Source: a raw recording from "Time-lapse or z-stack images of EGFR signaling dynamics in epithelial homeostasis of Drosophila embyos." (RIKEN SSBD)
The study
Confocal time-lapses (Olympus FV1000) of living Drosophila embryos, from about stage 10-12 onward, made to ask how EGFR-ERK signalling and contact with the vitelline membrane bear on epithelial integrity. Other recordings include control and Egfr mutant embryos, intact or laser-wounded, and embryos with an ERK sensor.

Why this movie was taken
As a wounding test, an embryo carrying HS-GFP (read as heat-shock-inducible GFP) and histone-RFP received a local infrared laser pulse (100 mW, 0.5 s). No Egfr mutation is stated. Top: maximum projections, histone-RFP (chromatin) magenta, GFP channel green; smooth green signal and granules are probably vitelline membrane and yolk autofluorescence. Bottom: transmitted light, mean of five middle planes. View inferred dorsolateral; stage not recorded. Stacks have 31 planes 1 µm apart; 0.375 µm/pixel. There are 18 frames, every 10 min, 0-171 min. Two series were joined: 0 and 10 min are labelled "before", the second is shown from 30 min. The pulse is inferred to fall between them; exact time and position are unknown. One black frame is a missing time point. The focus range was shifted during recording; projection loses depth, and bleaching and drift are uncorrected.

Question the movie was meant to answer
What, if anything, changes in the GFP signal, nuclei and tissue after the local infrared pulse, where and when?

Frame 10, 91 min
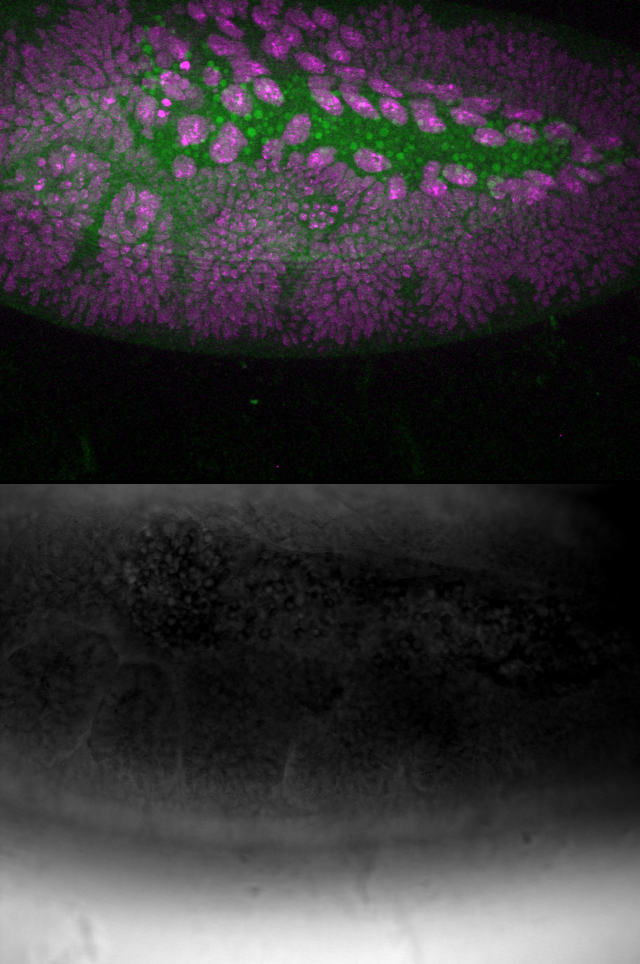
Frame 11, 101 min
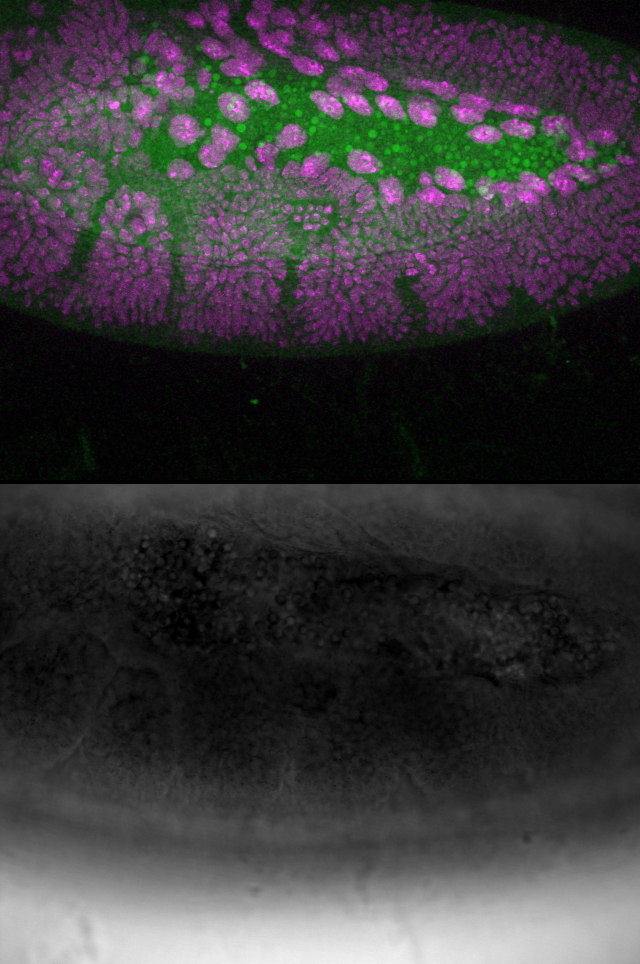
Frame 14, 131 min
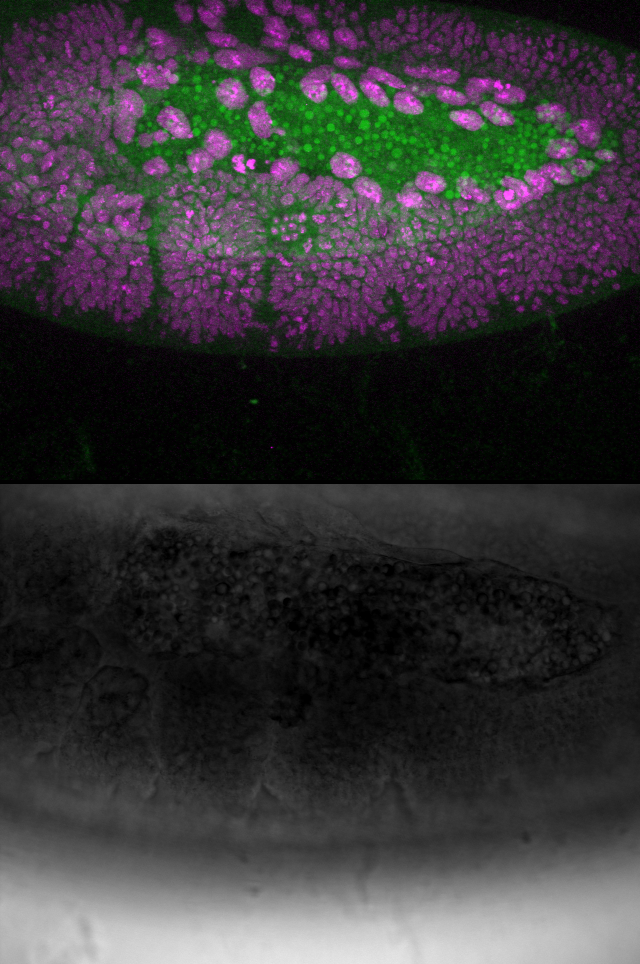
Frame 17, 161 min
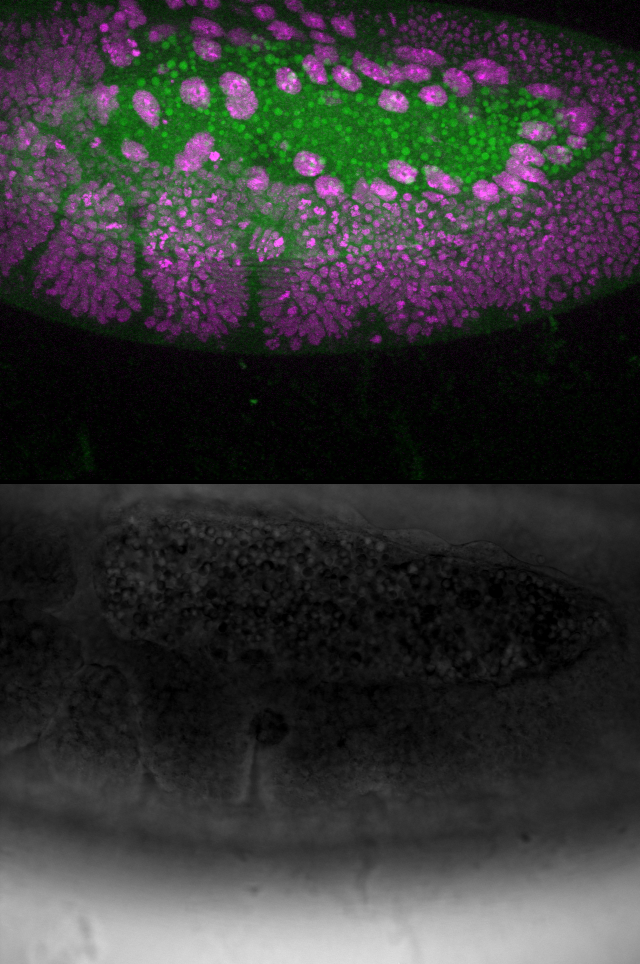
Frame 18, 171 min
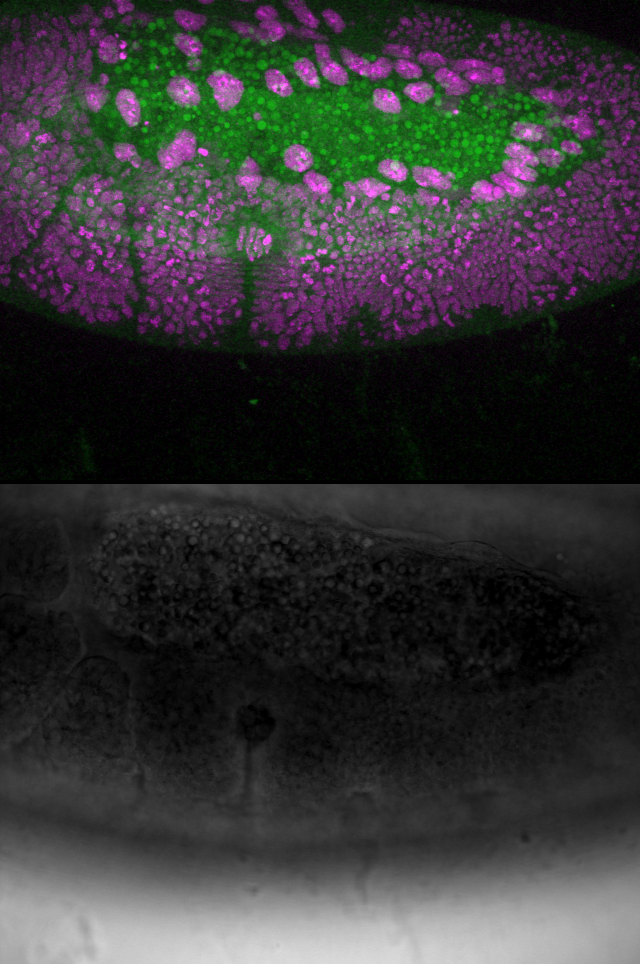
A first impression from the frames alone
The ordered nuclei change into a rosette and then near-parallel chromatin strips. Seen: after a long static phase the rows tighten by 141 min, and by 161-171 min the chromatin lies in a few narrow, near-parallel strips beside one bright mass. The shapes are neither normal interphase nuclei nor scattered apoptotic fragments. Inference: surrounding epithelium or the adjoining fold may squeeze the inert block mainly along one axis, flattening or merging nuclei, so the block could act as a passive strain gauge. Tilting of the plug could also turn rows into strips in projection.

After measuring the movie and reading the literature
Laser-hit cell block tips over; squeezing unlikely
In one fly embryo, a patch of about ten nuclei that stayed unchanged for an hour after an infrared pulse then turned into parallel strips, and its geometry fits a stiff block tipping over so that column-shaped nuclei are seen from the side, better than a block being squeezed.

The decisive test, 3D rendering of the stacks, could not be run: only projections are available, and this is one plug in one embryo with no replicate movie.

From 30 min a patch of about ten nuclei in rows, with one very bright body at its right end, sits in a dark gap while living cells move and divide around it. That it is the irradiated spot, and that heat killed the cells, is inference; the source paper used 100-150 mW pulses to make wounds.

The first reader's observation is correct. The layout is rigid within 0.2-0.6 px from 60 to 121 min. Rows close up at 141 min, form three horizontal bars at 151 min and near-vertical strips at 161-171 min.

The favoured reading, a squeeze that flattens or merges nuclei, is not supported. Columnar nuclei look like dots end-on and rods side-on. Keeping one layout and one rod shape, and changing only 3D orientation and shift, gives correlations of 0.82-0.89 over five frames. Warping the earlier picture in its plane gives 0.66 and 0.68 at 161-171 min, but 0.95 in the unchanged frame and 0.84 at 151 min, close to tilt's 0.86. The sharper test asks which spacing changed. In three of the four changed frames (151-171 min), spacing along the rods shrinks to 0.72, 0.43 and 0.43 while spacing across stays at 0.96-1.02. Tilt predicts this; a squeeze across the strips predicts the reverse. Random layouts did not match the true one (0 of 47 in a check with fewer starts; 0 of 8 with equal starts).

Against: at 141 min the same test found no rods and a spacing of 0.73 in one direction, so some compaction is possible; strips at 171 min bend; tilt angles change with the assumed rod shape; and the axis must swing sharply between 151 and 161 min.

The 'shape change' itself is thus mostly a product of projecting a turning object; averaging and display scaling would not make it, and living neighbours do not show it. A focus shift may contribute to the rise in projected signal (+51%).

What turns the plug, and whether it goes outwards or inwards, is untested. The paper reports basalward movement and detachment of the killed area, which fits a loose plug. Cauterised obstacles that later detach are known. What remains as new is the bodily toppling of an intact layout, in one case. The reader had named tilting as the alternative; the data favour it, so the block is not shown to be a strain gauge. If right, the original stacks will show undeformed rod-shaped nuclei lying near the image plane at 161-171 min.

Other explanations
1. Squeeze by fold or neighbours flattens or merges nuclei (first reader), as main cause: about 7%. For: neighbours' nuclei point at the plug and the groove meets it; frame 15 shows across-rod spacing 0.73; affine fit nearly equals tilt in frame 16 (0.84 against 0.86). Against: across-rod spacing is unchanged and along-rod spacing is shortened in 3 of 4 changed frames; affine fits are poor in frames 17-18; strip axis swings within 10 min.
2. Mild compaction or bending in addition to toppling: a sub-case of the main reading, perhaps 35 of its 85 points; frame 15 and the curved strips at 171 min favour it.
3. Other cells moved in: about 2%. The bright body persists and the true layout beats random layouts.
4. Late chromatin condensation or fragmentation: about 4%. Does not predict the foreshortening.
5. Focus shift or projection without motion: about 2%. Living neighbours do not change alike.

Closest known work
Nearest: PMC4846315 (opened, passages): infrared femtosecond cauterisation in Drosophila embryos makes fixed obstacles; those made 2-5 um below the surface resist movement and then detach. Same: inert treated tissue that can come loose. Differs: gastrula, other laser; no toppling in passages read.
PMC10108703 (opened, passages): the source; same wound method, basalward movement and detachment of the killed area. Left as new: the block keeps its nuclear layout and then topples.
PMC7005178 (opened, passages): boundaries are immobile only when cauterised at the epithelium-vitelline interface; no toppling in passages read.
PMC13042308 (opened, passages): cites damage to some cells above 13 mW in IR-LEGO work, so killing at 100 mW is plausible (setups differ).
PMC479041 (not opened, abstract only): larval wound cells orient towards a plug; different plug and stage.
Miao and Hayashi 2015, cited by the source, was not found by search.

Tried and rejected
Unbounded affine fit for frame 17 collapsed to a blur (stretches 6.2, 3.3); the bounded refit is used. A tilt fit with free rod length per frame (r 0.88, 0.84, 0.88, 0.83 for frames 14-17) stopped at the time limit before frame 18, gave different angles (43, 45, 54 degrees for frames 15-17 against 23, 25, 58), and was replaced by the fixed-shape fit. So tilt angles are model-dependent. Otsu object counts merge touching nuclei and are not used as counts; automatic peaks picked up neighbours. By eye no localised GFP rise in the patch (membrane and yolk glow present, not measured). Transmitted light shows a dark, scalloped, rounded body by 131-171 min, but the focus shift confounds timing. Total histone-RFP cannot be conserved or compared in a maximum projection, so the +51% is only supporting.

